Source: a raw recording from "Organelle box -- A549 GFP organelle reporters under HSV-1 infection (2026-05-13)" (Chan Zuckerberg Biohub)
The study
Live human lung adenocarcinoma cells (A549), each well carrying one GFP-tagged organelle marker, were filmed uninfected or after adding mCherry-tagged herpes simplex virus 1 (HSV-1) at MOI 3.

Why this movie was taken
It is one of 16 fields from infected well C5, in a collection made to record different organelles with and without virus; 9 uninfected fields (well D5) share this marker and display settings. Fields of one well may overlap and are not independent replicates. Nobody chose this field for what it shows. Top left: GFP-RAB11A, marking recycling endosomes, as a maximum projection that may not span the whole cell depth. Top right: label-free phase computed from brightfield, one plane. Bottom left: the virus's mCherry, which fills infected cells, one plane. Bottom right: Hoechst (DNA), one plane. Spinning-disk confocal, 0.352 µm per pixel. There are 8 frames, at 0, 3, 6, 9, 12, 15, 18 and 21 h after virus addition, so cells can move, divide or detach unseen between frames. Contrast is fixed, with gamma 0.7 for fluorescence; the brightest parts can saturate. Bleaching, drift and focus are uncorrected.

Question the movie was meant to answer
Over 21 h after virus addition, do the RAB11A signal, cell shape, viral mCherry and DNA stain change, and if so when and in which cells?

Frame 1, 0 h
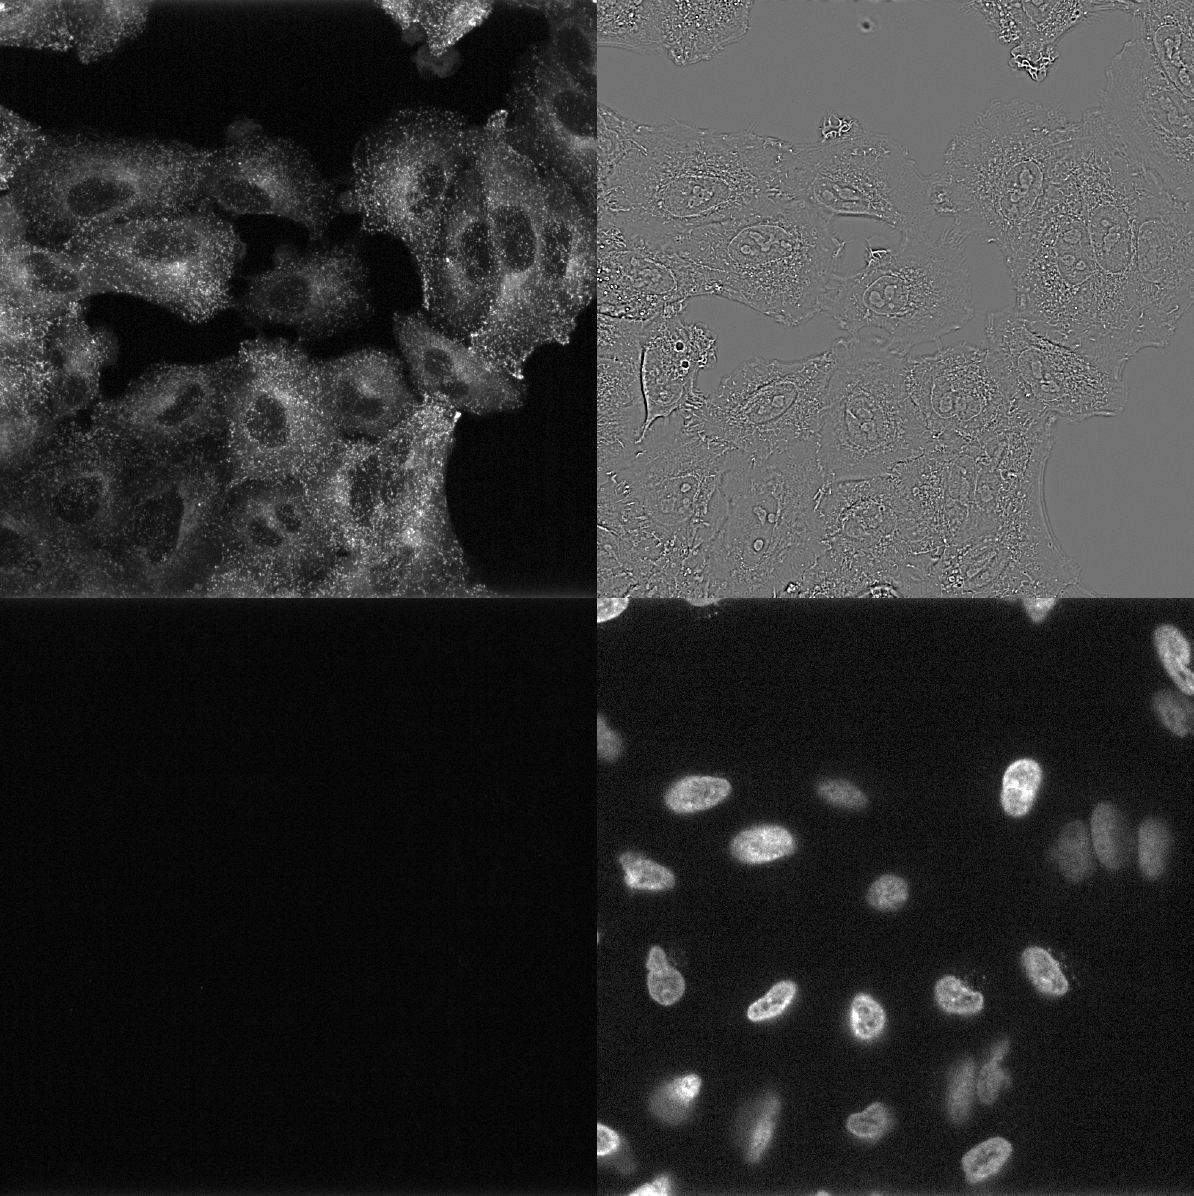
These A549 cells are running their normal recycling traffic, and the virus has not yet made itself visible. RAB11A is a small GTPase that, when GTP-bound, sits on recycling endosomes and recruits motor adaptors and tethers, so that internalised receptors and adhesion proteins return to the plasma membrane. In other cells these carriers gather around the centrosome and travel out along microtubules. Here GFP-RAB11A marks hundreds of separate puncta across each cytoplasm, above a diffuse haze that is probably cytosolic protein plus unresolved vesicles. Several cells have a brighter juxtanuclear patch, probably the pericentrosomal recycling compartment, and some concentrate puncta at free edges. Brightness differs between cells, probably reflecting expression level and thickness.

The cells form a patchy, well-spread sheet with thin margins and nucleoli visible in phase; one narrow, vacuolated cell at the left already looks stressed, too early to blame on HSV-1. Hoechst shows mostly smooth oval interphase nuclei with textured chromatin; the dimmer, blurred ones may lie outside the single focal plane.

Viral mCherry is absent, as expected before viral gene expression. HSV-1 replicates in the nucleus and uses host membranes for envelopment and exit, so the experiment asks whether infection reorganises this recycling system, and in which cells. At MOI 3, most cells should receive virus, though not in equal doses.

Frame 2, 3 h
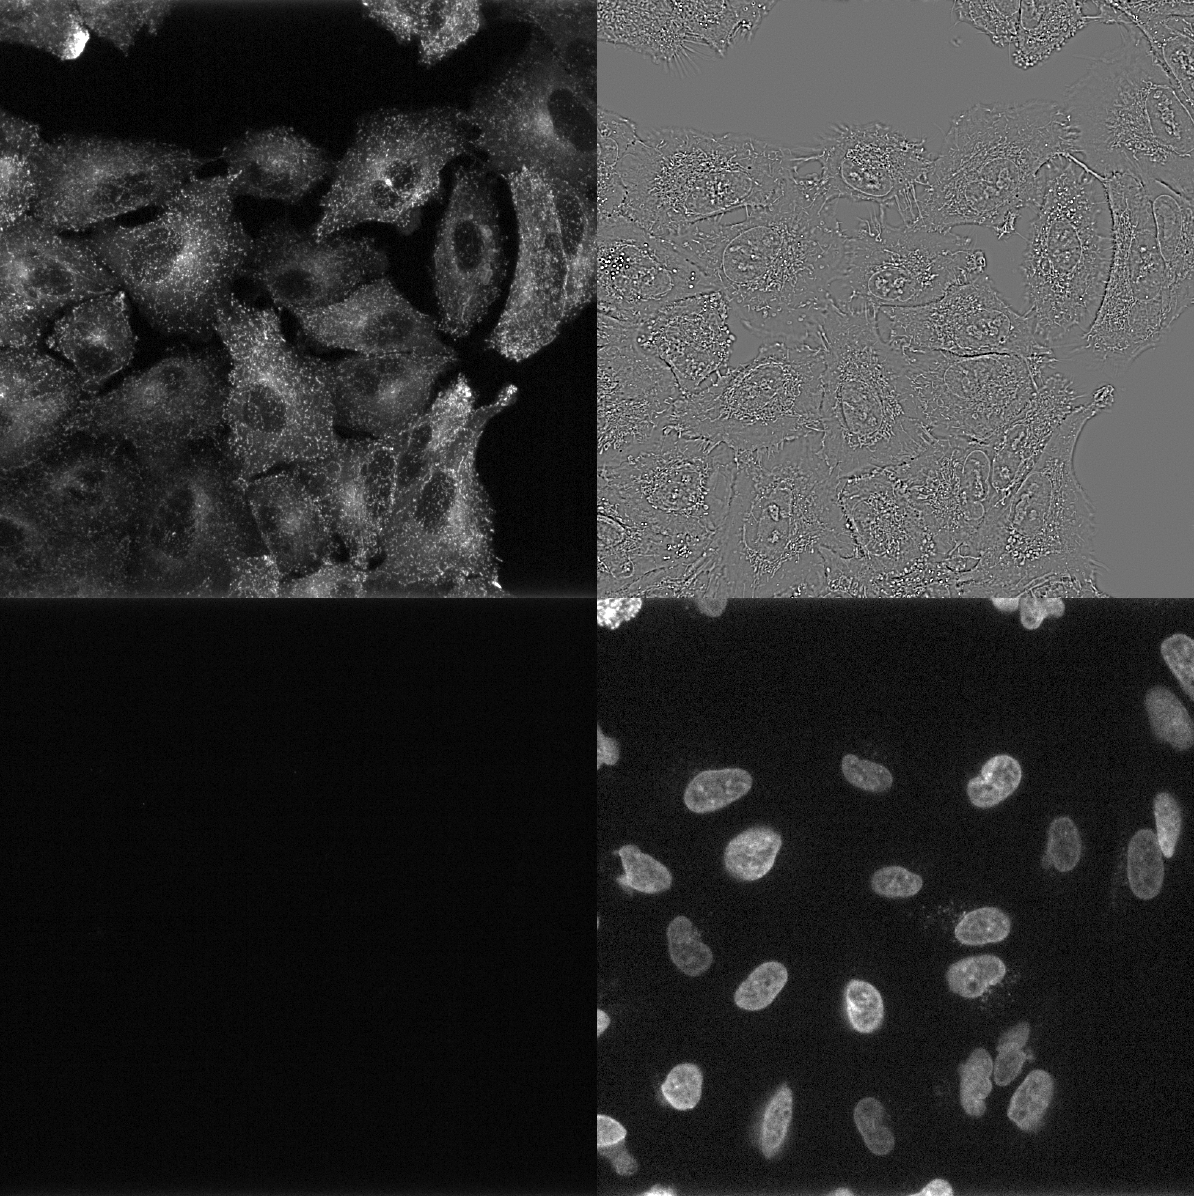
The A549 cells are mainly migrating and rearranging their contacts, with no detectable sign of viral gene expression. Viral mCherry is still absent. In other cells HSV-1 begins immediate-early transcription within the first few hours, so infection may be under way below detection; this frame cannot tell.

Cells have closed much of the central gap, one elongated cell moving in from the right edge, while the cluster at the right has loosened. Uninfected cells also migrate, so this need not be viral. The narrow, vacuolated cell at the left appears to have spread into a flat polygon, so my earlier "stressed" reading was probably a transient state.

RAB11A carriers remain dispersed, so recycling has not been broadly reorganised. One upper-right cell gains a compact juxtanuclear RAB11A focus, perhaps vesicles gathering at the centrosome. Dimmer GFP in some cells could reflect spreading or bleaching.

Nuclei keep textured chromatin; their sharper outlines probably reflect focus. The Hoechst specks beside a few nuclei were already present near some at 0 h, arguing against viral replication as their source.

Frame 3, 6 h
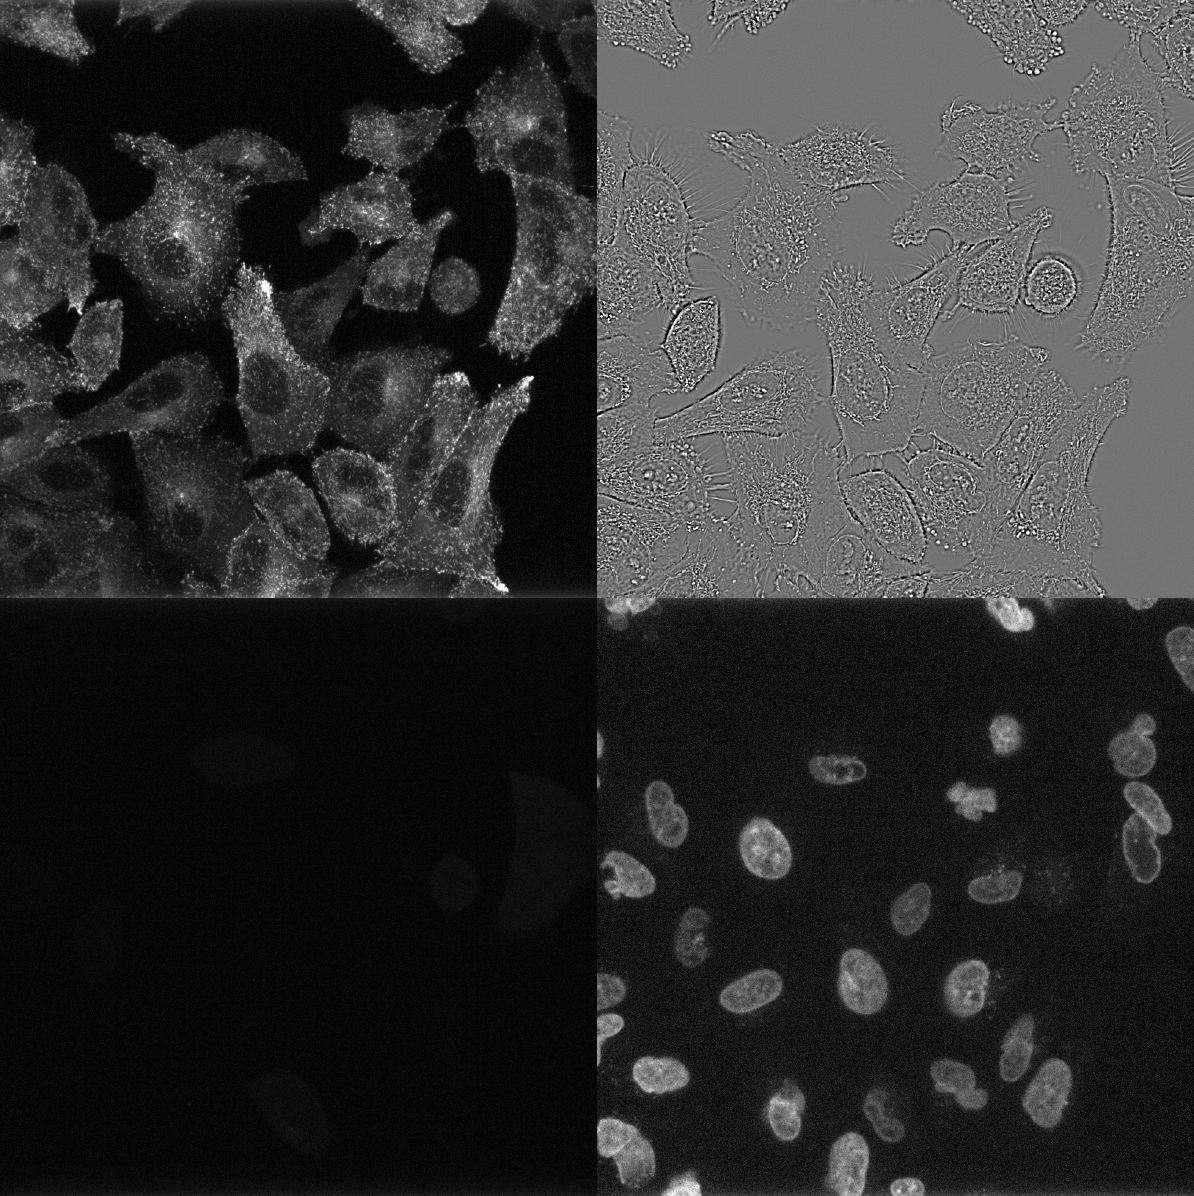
HSV-1 gene expression has probably begun: viral mCherry is now just detectable in about five cells, including the crescent-shaped cell at the upper gap, the large cell at the right and a newly rounded one beside it. Some of these nuclei show Hoechst thinned inside and stronger at the rim, as when replication compartments push host chromatin outward, though focus could contribute. The rounded cell's DNA lies mostly outside the focal plane and shows only specks, so this frame alone cannot tell infection-induced rounding from mitosis. The large right-hand cell holds two abutting nuclei inside one even mCherry territory, where a RAB11A-lined border separated two cells at 3 h; they may already have fused, though overlap is possible.

Many cells, including some without visible mCherry, have narrowed and pulled apart, leaving fine fibres at their edges. Uninfected fields do not retract like this over the same hours, so early infection below detection is the likelier reason for the weakened spreading.

RAB11A carriers stay punctate, gathering at some tips and margins, with no pattern particular to mCherry-positive cells. The upper-right cell with the juxtanuclear focus has probably divided: two smaller cells with compact, lobed nuclei occupy its place, each with roughly half the earlier Hoechst signal, so that focus may have been premitotic.

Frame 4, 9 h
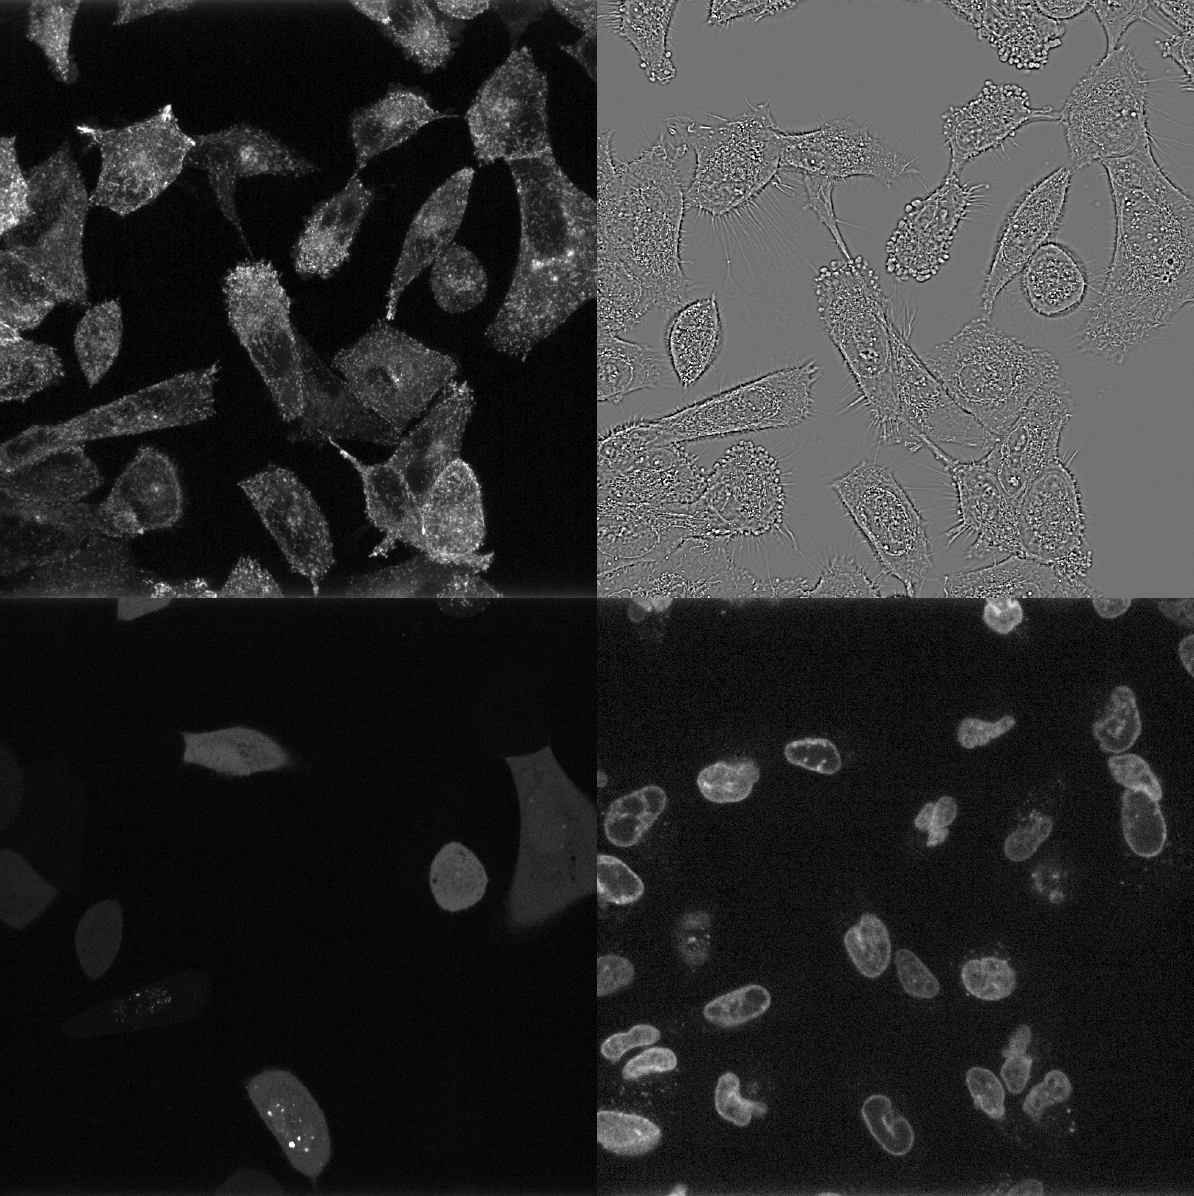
HSV-1 gene expression is now strong but uneven: viral mCherry has brightened sharply in the crescent-shaped, rounded and large right-hand cells and in a lower-central cell, and appears more weakly in several left-hand cells. Differences in virus dose or entry time could explain the stagger. Chromatin in several positive nuclei now forms a clear rim around Hoechst-poor interiors, strengthening the replication-compartment reading. Some cells whose mCherry barely exceeds background already have rims, so the reporter may lag infection. Bright mCherry spots over two nuclei may be sites where viral protein collects.

RAB11A carriers are coarser and more clustered near the nucleus in several positive cells, and the crescent-shaped cell has a few rounded compartments almost 3 µm across beside its cluster. That is perhaps early endosomal reorganisation, though contraction could crowd the carriers too.

The rounded cell has stayed round for another 3 h while its mCherry soared, which favours infection over mitosis. Retraction has widened the gaps, whereas uninfected cells keep filling theirs, so the contraction belongs to the infected culture. Some blebbing, shrunken cells lack mCherry, so it can precede or occur without detectable reporter.

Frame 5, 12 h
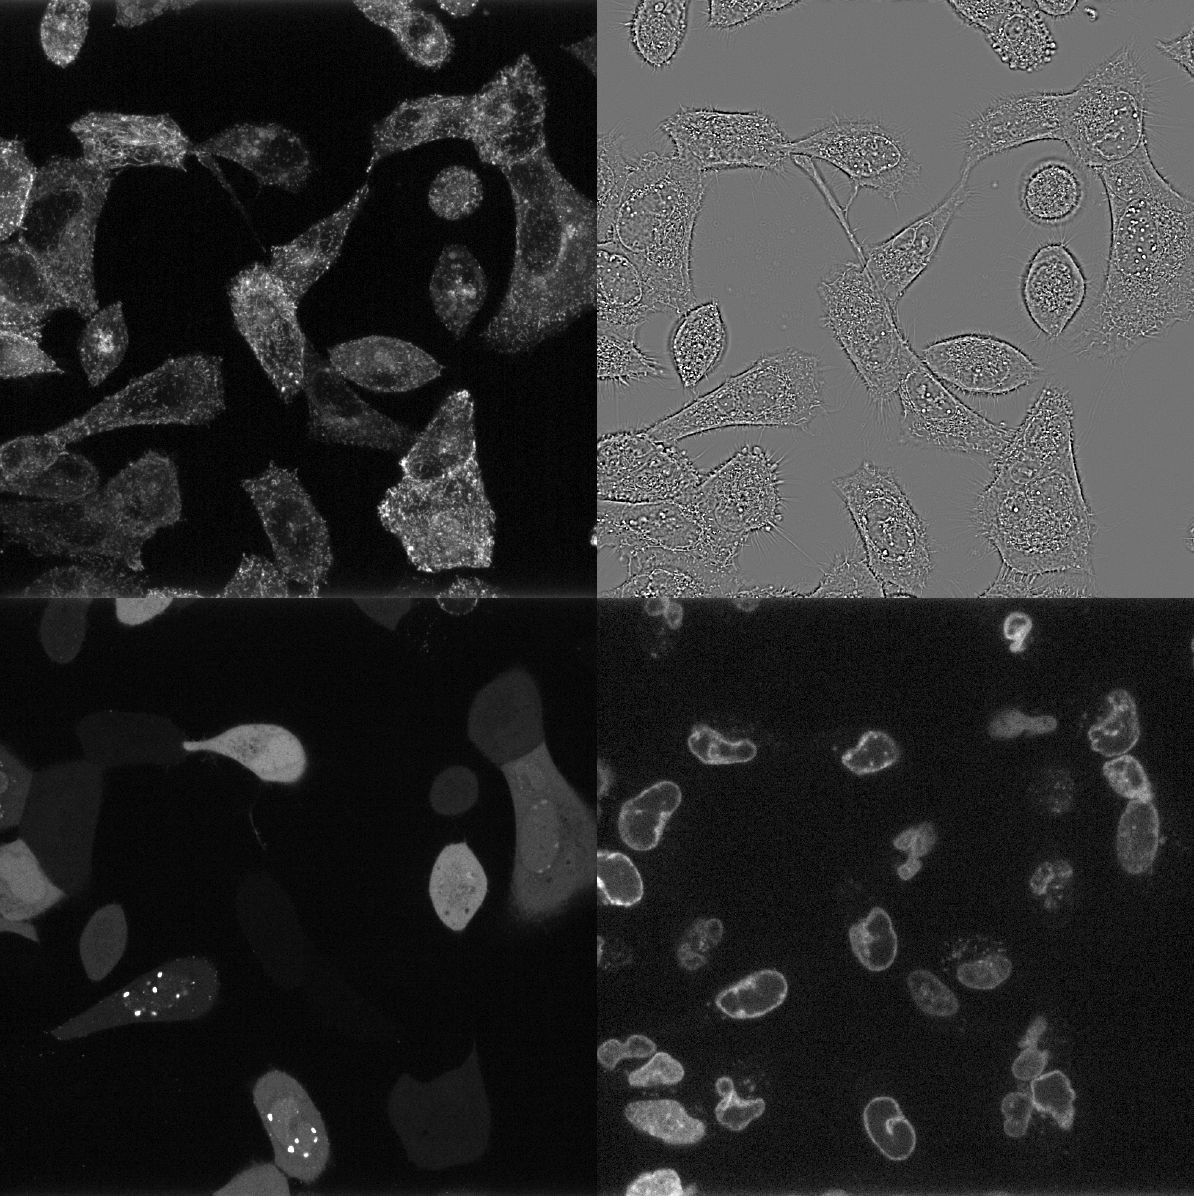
HSV-1 gene expression has now spread through much of the sheet. Viral mCherry brightens in cells already positive and appears faintly in the upper-left, central, far upper-right and lower-right cells. Several newly positive nuclei were already thinned or rimmed in Hoechst at 9 h, supporting the idea that the reporter lags infection. In the elongated left-hand cell, fine mCherry specks over the nucleus have become fewer, larger foci, perhaps viral protein coalescing within it.

Two lower-right cells have probably fused. At 9 h one was bright and one dim in RAB11A, each with its own nucleus; now a single large cell holds both nuclei, with even RAB11A and even, faint mCherry. HSV-1 glycoproteins can fuse cells, so this looks like an early syncytium.

RAB11A endosomes respond differently from cell to cell. Swollen, rounded compartments stand out in the crescent-shaped cell and the bright right-hand cell, both among the brightest for mCherry. Endosomes cluster near the nucleus in the small left-hand spindle, form long threads in the weakly positive upper-left cell, probably tubules or carriers aligned on microtubules, and stay scattered in the focus-bearing cells.

The bright rounded cell has probably drawn out into a spindle, while its formerly elongated neighbour has rounded and become weakly positive. The blebbing upper-middle cells have respread and smoothed, so the 9 h contraction was reversible rather than cell death.

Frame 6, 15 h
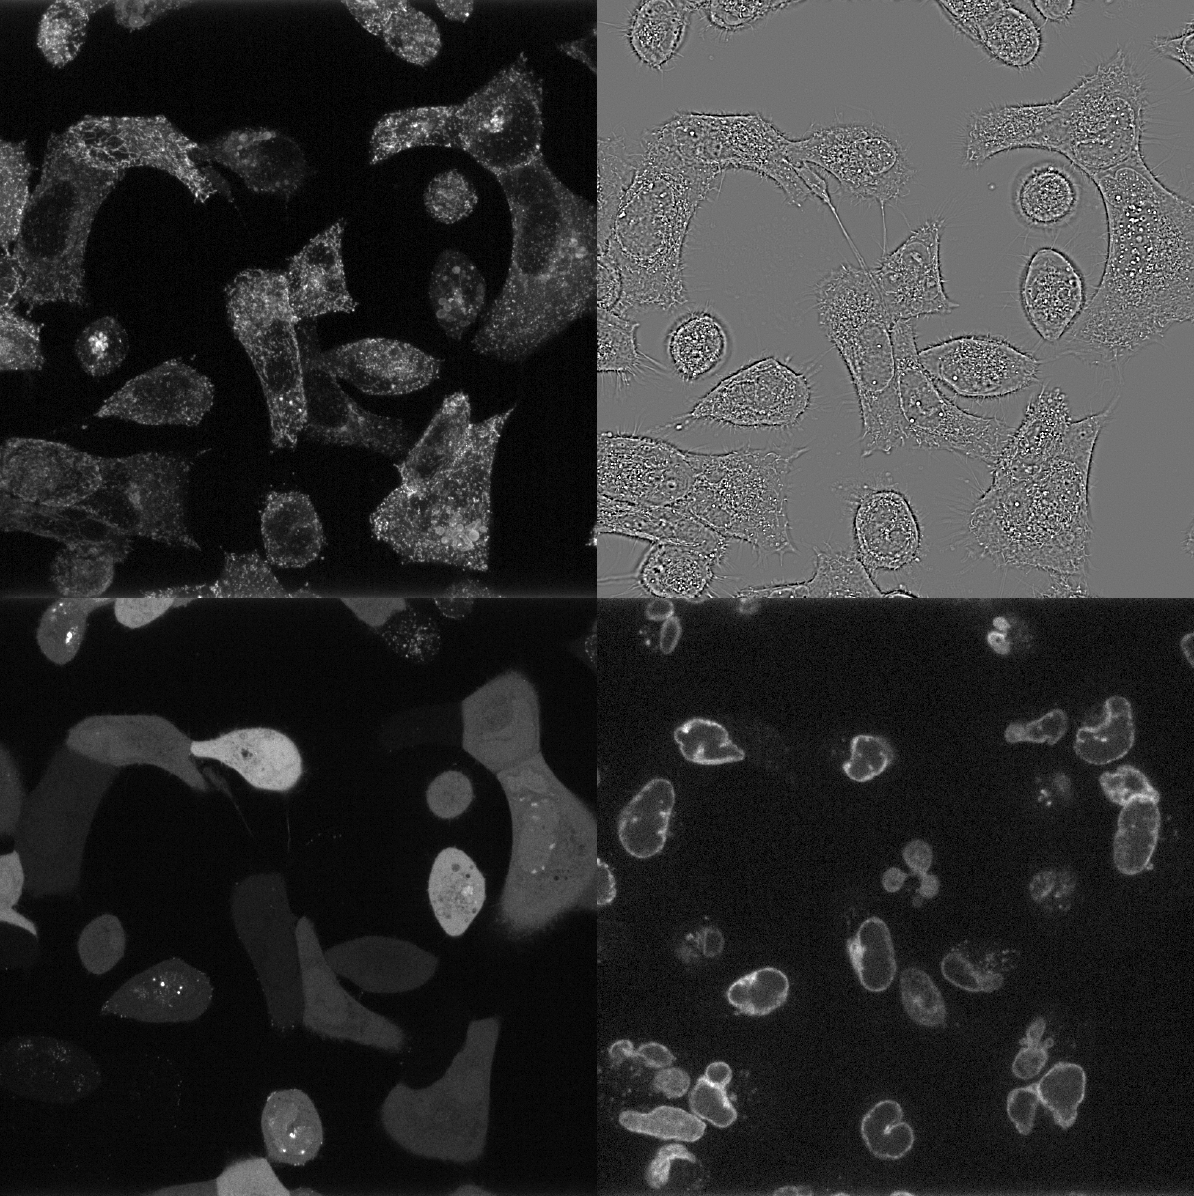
RAB11A membranes are being remodelled in more infected cells, while viral expression keeps rising in cells that were faint at 12 h: the upper-left, upper-right, lower-central and lower-right cells. The large two-nucleus lower-right cell has newly gained a cluster of swollen, rounded RAB11A-positive compartments, some 3–4 µm across, whereas those of the crescent-shaped cell persist and those of the bright right-hand spindle have become plainer. The spindle also has enlarged mCherry-free holes, some matching the RAB11A vacuoles. Endosomes may be fusing, or failing to shed membrane as tubules; HSV-1 wraps its particles in recycling endocytic membrane [PMC8262985], and stress could swell it too. The small left-hand cell has rounded around a coarse juxtanuclear cluster, whereas the upper-left cell's RAB11A threads now form a branching network. Swelling appeared earlier in two of the brightest cells, but the lower-right cell has only moderate mCherry, so viral load alone does not predict it.

The focus-bearing left-hand cell has shortened and its lower-central counterpart has rounded. Their mCherry foci are smaller or fewer, so my coalescence reading was too simple; the foci may dissolve, move or leave the focal plane. A lower-left cell now shows fine mCherry specks with faint diffuse signal, still separated by a clear border from its neighbour.

Chromatin rims persist. The upper-central cell, with mCherry barely above background, has separated nuclear lobes, so lobing alone does not mark infection.

